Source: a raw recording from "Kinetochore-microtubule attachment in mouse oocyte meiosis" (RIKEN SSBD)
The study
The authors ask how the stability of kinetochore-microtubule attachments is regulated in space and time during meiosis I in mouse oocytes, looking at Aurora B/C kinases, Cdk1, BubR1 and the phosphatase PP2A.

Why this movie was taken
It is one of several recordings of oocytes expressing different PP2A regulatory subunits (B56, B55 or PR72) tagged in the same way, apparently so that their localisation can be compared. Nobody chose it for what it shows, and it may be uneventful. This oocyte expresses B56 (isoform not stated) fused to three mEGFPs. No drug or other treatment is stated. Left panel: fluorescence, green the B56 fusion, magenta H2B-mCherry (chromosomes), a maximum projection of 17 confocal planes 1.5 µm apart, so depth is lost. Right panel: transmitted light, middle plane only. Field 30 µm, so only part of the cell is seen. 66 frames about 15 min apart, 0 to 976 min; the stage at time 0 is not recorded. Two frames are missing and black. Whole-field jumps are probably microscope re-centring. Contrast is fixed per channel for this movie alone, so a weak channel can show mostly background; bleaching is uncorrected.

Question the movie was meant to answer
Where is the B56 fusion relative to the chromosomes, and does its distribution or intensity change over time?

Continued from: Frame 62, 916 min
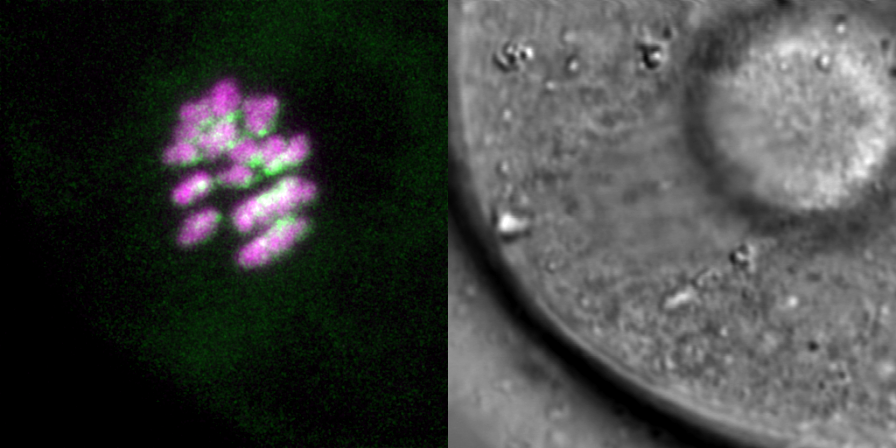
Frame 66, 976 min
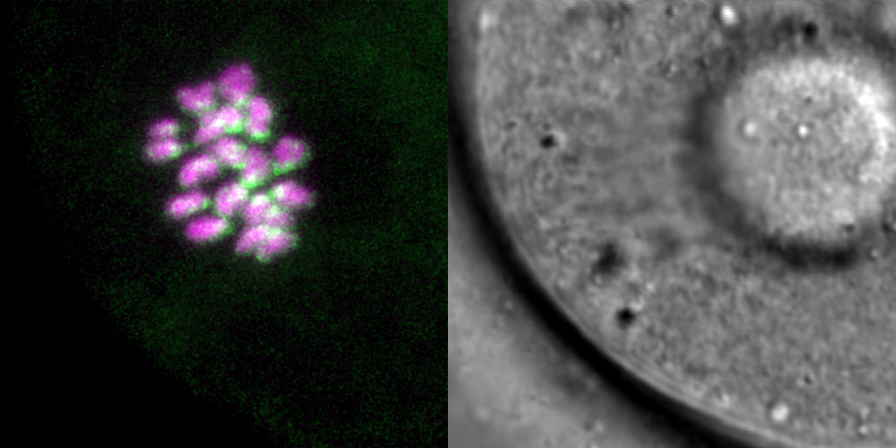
The oocyte remains in meiosis II to the end of the recording, with its chromosomes condensed and no sign of sister chromatids parting. Its dyads lie in parallel rows by 946–961 min, when the group narrows to about 9 µm, then look rounder and spread to about 11 by 13 µm at 976 min. This repeats the 871–916 min alternation, so a wobbling spindle axis explains it better than alignment being gained and lost. About 18 bodies are now countable, close to the 20 dyads expected. Streaks parallel to many dyads support a spindle there. Metaphase II arrest is likely but unproven.

B56-3mEGFP persists and has nearly levelled off, often on group-facing dyad ends; the upper-right dyad at 946–961 min carries a distinct inner crescent. Sustained pericentromeric or kinetochore binding fits.

The rounded body beside the spindle, about 12 µm across, shows no H2B and excludes the B56 haze. It is not the polar body, which was visible beside it as a separate compartment at 661 min before leaving the field. Similar smooth, refractile spheres occur in sister oocytes, so it is probably a vacuole or an injected oil droplet.

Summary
Rising Cdk1 activity probably drives this oocyte from prophase arrest into meiosis I. At 0 min chromatin surrounds an intact nucleolus; by 15 min the nucleolus is gone, and by 30–75 min condensed bivalents are scattering, probably over growing microtubules. They then regroup, share a common axis at about 270–375 min, and by 405–435 min form a disc of rounded bodies, probably a plate seen nearly end-on. From 165–180 min B56-3mEGFP appears at their ends and margins, probably at kinetochores, and builds up steadily until about 420 min. There PP2A could oppose Aurora B/C and stabilise attachments; neither attachments nor phosphatase activity are visible.

Anaphase I probably begins between 435 and 450 min, when bivalents give way to smaller, slender bodies and B56 drops sharply; two separate sets are clear by 496 min. B56 then concentrates in a body between them, probably the midzone and midbody. The chromosomes stay condensed and probably enter meiosis II directly, and a polar body compartment is visible by 601 min. Faint B56 foci return from about 556 min and strengthen on the retained dyads until they nearly level off by 976 min, without visible sister separation.

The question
Largely answered for this oocyte. B56-3mEGFP is a near-noise haze without clear foci early (0–150 min), lies as spots at bivalent ends and margins in later meiosis I (about 5 at 165, 29 at 240, 51 at 405 min), leaves them at 450–465 min, sits in a body between separated sets around anaphase (480–541 min, remnant to 616 min), and forms growing foci on dyads in meiosis II.

Its chromosomal excess over the surroundings rises about sixfold from 240 to 420 min and again about sixfold from 601 to 976 min, while the cytoplasmic haze stays nearly level and H2B rises by at most about half. Local recruitment therefore explains both gains better than expression, and bleaching could only hide part of them. This agrees with other work in which PP2A-B56 accumulates on kinetochores toward metaphase I [PMC7072534]. Depth shifts limit exact values. In two sister B56 oocytes the midzone body is equally clear and dyads also brighten late, but meiosis I foci are much weaker relative to haze; a B55 oocyte shows neither foci nor body. Without centromere or kinetochore markers, kinetochore and pericentromeric pools are inseparable.

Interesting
First, B56 leaves the chromosomes at 450–465 min and gathers between the separating sets, in a body that tightens and brightens to 541 min. PP2A-B56 may act at the anaphase midzone. Confidence is high for the body and good for its identity, given the same body at the constriction in sister oocytes. Image B56 with tubulin and PRC1, including untagged B56 by immunostaining.

Second, meiosis II dyads carry B56 mainly on group-facing ends (781–976 min), while the polar body set shows only occasional weak foci while visible. Centromeres may be held centrally with arms outward, and the egg's set may reload B56 preferentially. Confidence is moderate for the position, low for the difference between sets, which could reflect depth. Add centromere and membrane markers, then deplete SGO2 or mutate B56's BubR1-binding pocket.

Third, two ring-like rim bivalents carry B56 toward the group (405–435 min). This could mark bivalents not yet bioriented; confidence is low, as opposite kinetochore pairs would superimpose in a plate seen end-on. Track kinetochores in 3D, measure interkinetochore stretch and assay cold-stable microtubules.

